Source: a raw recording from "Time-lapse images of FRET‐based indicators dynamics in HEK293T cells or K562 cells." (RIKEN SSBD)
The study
Clustered protocadherins are cell-surface adhesion proteins involved in neuronal self-recognition. Fluorescent donor and acceptor versions are tested for FRET between cells; the collection compares original with optimized linkers, and matched with mismatched protocadherin pairs.

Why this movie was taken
It is one of several recordings of the matched γB2 pair with optimized linkers. Two separately transfected live HEK293T populations were mixed and imaged 24 h later: one expresses mouse γB2 with mTurquoise2 (donor) in EC1, the other γB2 with Venus (acceptor) in EC5; both lack the intracellular domain. Top, cyan: donor, 405 nm excitation. Bottom, yellow: acceptor excited directly at 515 nm, not a FRET channel. Both panels show the same 27.6 x 7.2 µm field, one confocal plane, 0.046 µm per displayed pixel. 60 frames, about 1.03 s apart, 0 to 60.8 s. Between frames 10 (9.3 s) and 11 (10.4 s), a 515 nm pulse was aimed at an undrawn 2.8 µm circle, about 24% from the left and 38% from the top of each panel, to bleach Venus. Lightly smoothed; fixed contrast per channel; no drift or fading correction; brightest donor pixels saturate.

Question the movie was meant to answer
Does donor or acceptor signal at the contact change after the pulse, where, and how does it behave over the following minute?

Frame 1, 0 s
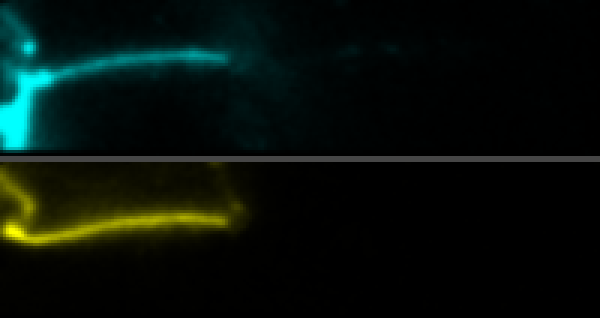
Two HEK293T cells are holding on to each other through γB2 protocadherin, one displaying the mTurquoise2 version and its neighbour the Venus version. From structural work, matching protocadherins bind across the gap with EC1–EC4 antiparallel, so EC1 of one lies against EC4 of its partner. That should bring the donor in EC1 close to the acceptor in EC5, near enough for energy transfer that dims the donor. In other work, cis-dimers joined by these trans bonds build zipper-like lattices that hold protein at contacts. Losing the intracellular domain leaves the extracellular adhesion intact.

Both proteins now follow the same curved interface, roughly 8–9 µm long, as expected for a matched contact. Faint Venus haze above it and Venus-marked membrane turning upward at its ends suggest the acceptor cell lies above, with the donor cell probably below. Donor is unevenly distributed, saturating at the left-hand junction, where its changes cannot be read.

Overlap alone cannot prove FRET, because confocal resolution is far coarser than FRET distances. The coming pulse will bleach Venus along the middle of the contact: if donors there are being quenched, they should brighten locally, and any Venus recovery will report how freely γB2 exchanges.

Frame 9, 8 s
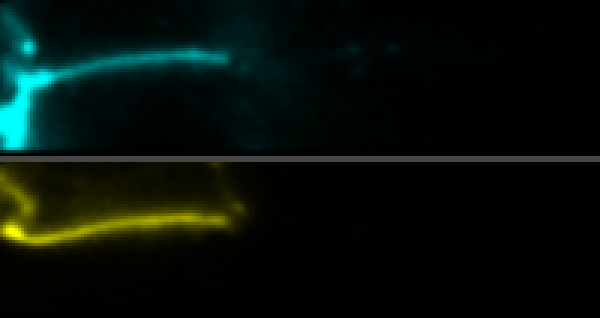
The γB2 contact is holding steady: neither the length and curve of the interface nor the pattern of donor and acceptor along it changes. This fits an adhesion already mature after 24 h of co-culture, with about as much γB2 arriving at each stretch as leaving. It does not show that the molecules are fixed in place, because a balanced exchange of identical proteins would look the same. Only bleaching can tell those apart.

The two labels do not age alike. mTurquoise2 in the middle of the contact stays level, but Venus already fades all along it by about 0.5% per second, roughly 5% so far. The evenness of that loss and the unmoved contact point to bleaching by routine imaging rather than loss of γB2. Quenching, if present, is not visibly drifting yet, and a local donor rise right after the pulse would stand out against this flat baseline. Beyond the contact's free end, a few faint donor spots shift and flicker, probably vesicles or bits of out-of-focus membrane in the donor cell, with no visible effect on the junction.

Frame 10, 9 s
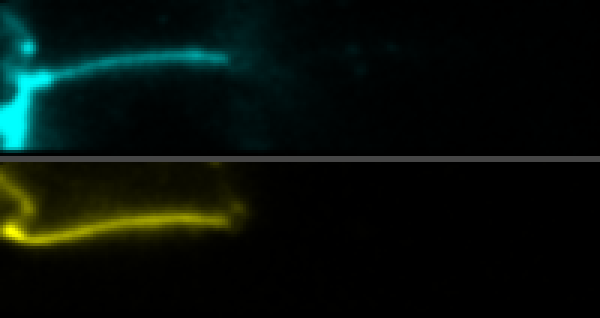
The γB2 contact has not visibly changed in this last second before the pulse. mTurquoise2 and Venus still trace the same curved interface, and the slight dimming of the donor spot beside the junction and of the donor near the contact's free end is no larger than frame-to-frame flicker. Both cells therefore enter the bleach with a steady amount of γB2 along the contact, and neither membrane is pulling away or sliding.

That steadiness makes the test cleaner. The target covers about the middle third of the contact, where the donor is below saturation, and the stretches on either side can serve as unbleached references. If trans-bound γB2 is quenching the donor, mTurquoise2 should rise only where Venus is lost. A rise along the whole contact would instead suggest a focus shift or membrane movement, and no donor change would leave FRET undetected despite the close adhesion.

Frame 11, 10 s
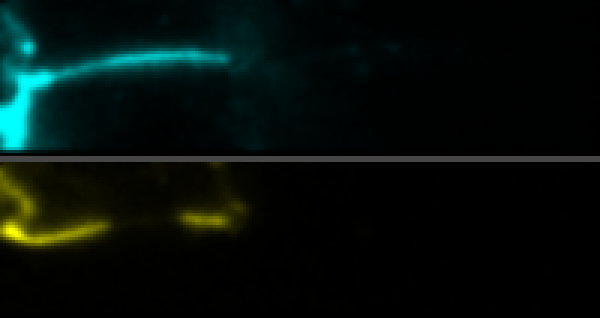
The γB2 donors in the middle of the contact have been released from quenching. The pulse destroyed about 90% of the Venus signal along a stretch of about 3 µm, and mTurquoise2 brightened by about half over the same stretch within about a second. At both margins, where Venus was only partly lost, the donor rose less. The membrane has not moved, and donor nearer the junction changed by only a few percent, which argues against a focus shift.

This is what energy transfer between the two cells predicts: bleached Venus can no longer take energy from donors in the opposing membrane, so they emit it themselves. The adhesion is probably intact, since bleaching darkens the fluorophore without removing γB2. Two optical alternatives look weaker. Yellow light can itself brighten some cyan proteins, but by only 10–15% in other work (PMC3072413). Conversion of Venus into a cyan product should also brighten the bleached Venus haze inside the acceptor cell, yet that haze lost signal without a matching donor gain.

The neighbouring flanks also lost about 15% of their Venus, probably to stray light from the pulse. The gap's edges show little Venus-γB2 has exchanged so far.

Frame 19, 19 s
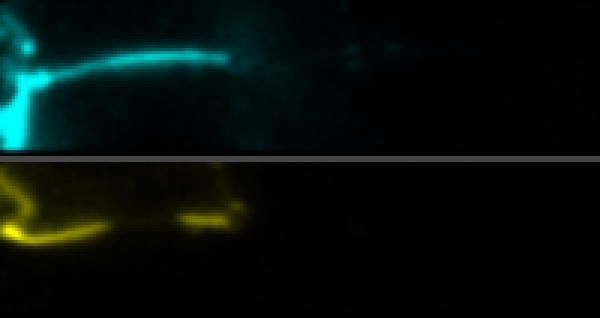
The γB2 in the contact is barely exchanging. Nine seconds after the pulse, the bleached stretch of the acceptor membrane is still almost empty of Venus, and both bright flanks end where they did at 10 s, with no visible inward creep. A freely diffusing membrane protein, at typical rates of a few tenths of a µm² per second, should by now have blurred those edges and begun filling a 3 µm gap. Most Venus-γB2 here is therefore held in place, probably by trans bonds and the cis-linked lattice. Since the intracellular domain is missing, direct anchoring through it cannot be the cause, though crowding could contribute. The flanks themselves fade by several percent all along their length, as before the pulse, which fits continued imaging bleach rather than protein draining into the gap.

mTurquoise2 stays raised opposite the gap and even brightens a little further, from about 50% to 55% above its starting level. No renewed quenching is visible, as expected if few intact acceptors have arrived. This does not show that the donors themselves are immobile. The unmoved contact indicates that adhesion persists.

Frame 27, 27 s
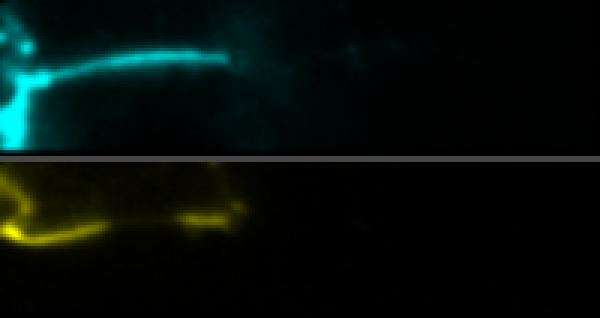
The γB2 lattice is still holding its bleached patch in place 17 s after the pulse. The Venus gap remains about 3 µm wide and nearly empty, and the flank edges have moved by less than 0.1 µm. Even at 0.1 µm²/s, Venus-γB2 would by now have spread nearly 2 µm, so most of it is probably moving far more slowly, as expected if trans and cis bonds trap it. Little replacement protein has visibly been delivered to the gap from inside the cell either.

mTurquoise2 opposite the gap holds at a little over one and a half times its starting level, with no loss since 19 s, so there is no sign of renewed quenching. The Venus flanks keep fading, now to roughly three quarters of their starting level. The decline continues at nearly its pre-pulse pace and reaches stretches far from the gap, so it is probably imaging bleach. An outer donor spot has brightened beside the junction, probably a vesicle or membrane fold, without disturbing the contact.

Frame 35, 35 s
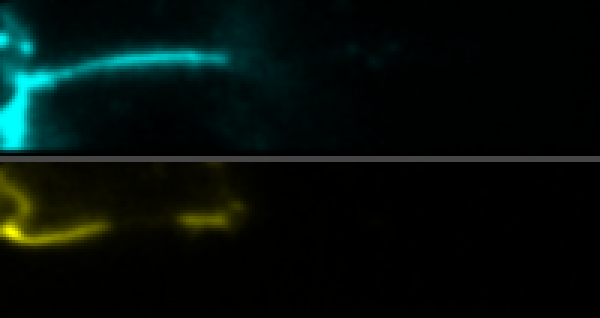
The bleached γB2 is still locked in its stretch of the acceptor membrane 25 s after the pulse. The Venus gap stays about 3 µm wide, its flanks end where they did at 27 s, and the faint signal inside shows no rise. Even at 0.01 µm²/s, intact Venus-γB2 would by now have spread about 0.7 µm, enough to soften both edges noticeably. Most of the protein must therefore be slower still, which favours trapping in a bonded lattice over crowding alone. Without any patchy refilling, delivery from inside the cell also looks negligible on this timescale.

mTurquoise2 opposite the gap stays raised and level, because its partners are still dark. Along the flanks, Venus has faded to about 70% of its starting level while donor has crept up by about 8–13%. Imaging is probably removing acceptors there one by one and slowly releasing their donors too, as energy transfer predicts, though slow gathering of donor could add to it.

The outer donor spot beside the junction has brightened further while the inner one stays constant, and both hold their positions, so they are probably membrane folds or docked vesicles rather than freely travelling ones.

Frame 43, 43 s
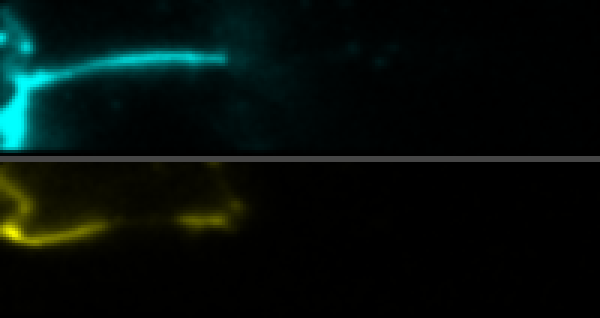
The bleached γB2 remains trapped 33 s after the pulse: the gap is still about 3 µm wide with only a trace of Venus signal. The lack of refilling also says something about the fluorophore. YFP can switch reversibly into dark states (PMC4169462), and 405 nm light revives a related GFP-based sensor (PMC5987426). Here Venus stays dark despite repeated 405 nm donor imaging, so most of it was probably destroyed permanently.

mTurquoise2 opposite the gap accordingly stays bright, as expected for donors whose partners can no longer accept energy. Both Venus flanks have dimmed to about two thirds of their starting level, and donor there is still creeping upward. Focus drift would be expected to dim both labels, so acceptor bleaching with gradual donor release fits better than drift or loss of γB2; the contact also holds its length and shape.

At the gap's junction-side edge, a very faint Venus patch has just extended inward, perhaps a vesicle or a little intact protein, far too weak to count as refilling. A faint donor spot also appears below the contact, probably a vesicle passing through focus; it does not visibly reach the contact.

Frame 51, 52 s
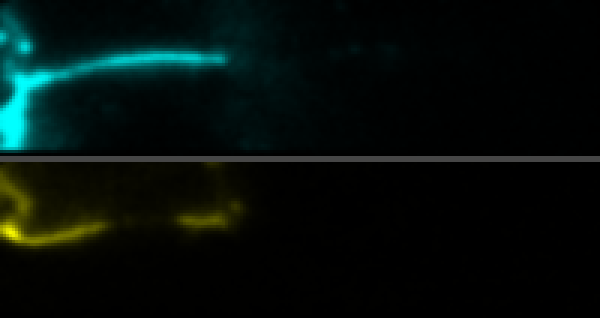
The γB2 lattice has changed little 42 s after the pulse: the acceptor membrane still carries a dark stretch about 3 µm wide, with no general rise inside it. The faint Venus patch at its junction-side margin has crept roughly half a µm into the gap. It is only about a tenth as bright as the flank, so at most a vesicle or a very small mobile fraction is moving. The main edges have softened only slightly. Protein diffusing at 0.001 µm²/s would have spread about 0.3 µm, near the limit of what can be seen here, so most Venus-γB2 has a mobility of roughly that order or lower.

Single γB2 trans bonds are fairly weak in solution, with a dissociation constant near 22 µM (PMC5106212), so individual bonds may still break. A freed molecule probably rebinds, or stays tethered through its neighbours, before it can move away.

mTurquoise2 opposite the gap is level at about 1.6 times its starting brightness, while Venus fades and donor rises slowly along both flanks. One donor spot beside the junction faded and partly returned, and the spot below the contact dimmed, probably from small movements through focus. Neither changed the adhesion.

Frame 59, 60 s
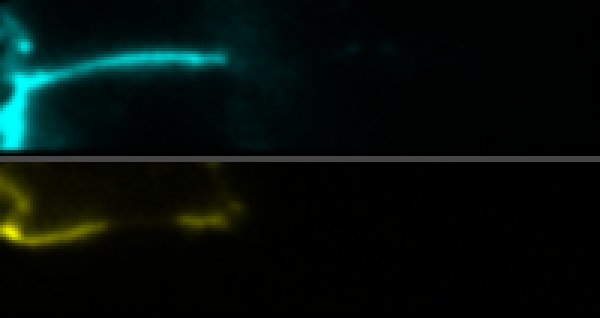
The γB2 contact ends the movie essentially as the pulse left it. Fifty seconds on, the acceptor membrane still carries a nearly dark stretch about 3 µm wide; the faint patch inside it has gone, and intact Venus-γB2 has not advanced appreciably from either flank. mTurquoise2 opposite it stays at about 1.6 times its starting level, with no decline since 52 s. Along the flanks, Venus is down to about 60% and donor is up by about 10–20%, close to the release expected if imaging bleach is removing acceptors there too. The outer donor spot beside the junction persisted and then faded at the end, so it is probably moving through focus.

Over the minute, acceptor loss and donor gain appeared together, in the same place, and both persisted. The simplest reading is FRET between the two cells' bound γB2, held in a lattice that exchanges little on this timescale. Slower turnover over minutes remains possible. A mismatched pair given the same pulse would test whether the donor rise needs trans-binding, and bleaching Venus-only contacts would test more directly for a cyan photoproduct.

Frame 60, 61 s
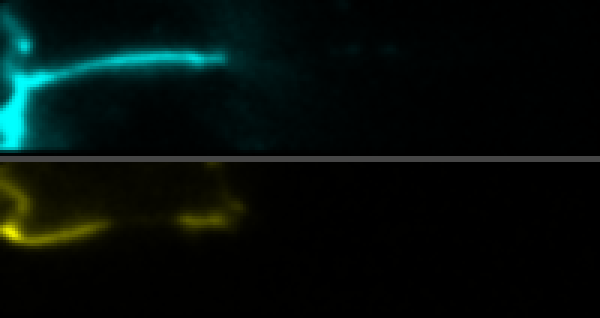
The γB2 contact does not visibly change in this last second: Venus is still missing from the same stretch of the acceptor membrane, both flanks end where they did, and mTurquoise2 opposite the gap stays raised. The slight donor dimming near the free end is within flicker. One second adds little to the mobility estimate, but it shows no late start of Venus return at the end of the recording, about 51 s after the pulse.

The slow exchange has been measured only for Venus-γB2. Donor molecules could swap along their own membrane and still look bright wherever their partners are dark, although trans bonding to a trapped partner probably holds them too. Bleaching mTurquoise2 in a similar stretch would test that, and following Venus for many minutes would show whether the lattice eventually renews itself.

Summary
Two HEK293T cells adhere through matched γB2 protocadherins, one carrying mTurquoise2 in EC1 and the other Venus in EC5. From structural work, EC1–EC4 bind antiparallel across the gap (PMC8901172), which should bring donor and acceptor close enough for energy transfer. From 0 to 9.3 s both proteins followed the same 8–9 µm interface, whose length and shape held steady, while Venus faded by about 0.5% per second, probably from imaging.

By 10.4 s the pulse had removed about 90% of the Venus signal from about 3 µm of the contact, and mTurquoise2 had brightened by about half opposite it. The donors were probably released from quenching, while γB2 itself probably stayed in place, because the contact neither moved nor opened. Through 60.8 s Venus did not refill the gap, its edges barely softened, and the donor held at about 1.6 times its starting level without declining. Along the flanks Venus fell to about 60% and donor crept up by 10–20%, as expected if imaging slowly bleached acceptors there too. Most Venus-γB2 therefore moves at about 0.001 µm²/s or less, probably because trans and cis bonds trap it in a lattice. This holding does not need the intracellular domain, which both constructs lack. Its absence may even help: the related γB4 forms ordered arrays at cell contacts without that domain but no regular array when full length (PMC11830823).

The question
Yes. Venus was lost and mTurquoise2 rose over the same middle stretch between 9.3 and 10.4 s, with smaller donor gains at both partly bleached margins. Comparing the 9 s and 10 s frames shows this; 27, 52 and 61 s show both changes persisting, without Venus refilling or any return of the donor toward baseline.

The movie answers where, when and how long clearly, and whether FRET is the cause only partly. FRET is the simplest reading. Bleached Venus inside the acceptor cell gained no matching donor signal, which argues against a cyan photoproduct. Companion matched contacts with the same linkers rose by about 45–65%, but two with the original linkers by only about 18%, after similar Venus loss, as expected if geometry sets the transfer. One matched contact cannot show that the rise requires specific binding. Saturated donor at the junction cannot be read quantitatively.

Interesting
1. Both proteins are much stronger along the contact than at its free end, where the Venus cell's upturned edge carries only about a sixth of the contact's Venus. Trans binding may gather γB2 in the contact. The upturned edge at the junction differs: its Venus is about two thirds as bright and coincides with donor, so it may be another contact. Confidence is moderate, because membrane angle and focus also affect brightness. Three-dimensional imaging of matched and mismatched pairs, corrected for membrane area, would test this.

2. Donor saturates below the junction, where little Venus is visible. This could be a contact between two donor cells, holding γB2 in both membranes without quenching, or simply a fold or internal pool. Its saturated area shrank by about 30% over the minute while donor along the contact rose, as expected if slow donor fading is masked in the contact by release from quenching, though reshaping could also do this. Confidence is low. A membrane dye with lower-gain z-stacks would distinguish these, and bleaching Venus nearby should leave donor there unchanged.

3. Two faint signals hint at small traffic. A second donor spot beside the junction brightened at about 27 s, dipped near 46–50 s and faded by 61 s, and a weak Venus patch crept about half a µm into the gap between about 42 and 52 s before disappearing. They could be γB2 vesicles, though focus movement explains the donor spot equally well and the Venus patch is near the detection limit. Confidence is low. Fast z-stacks with endosome markers, or blocking endocytosis, would test this.

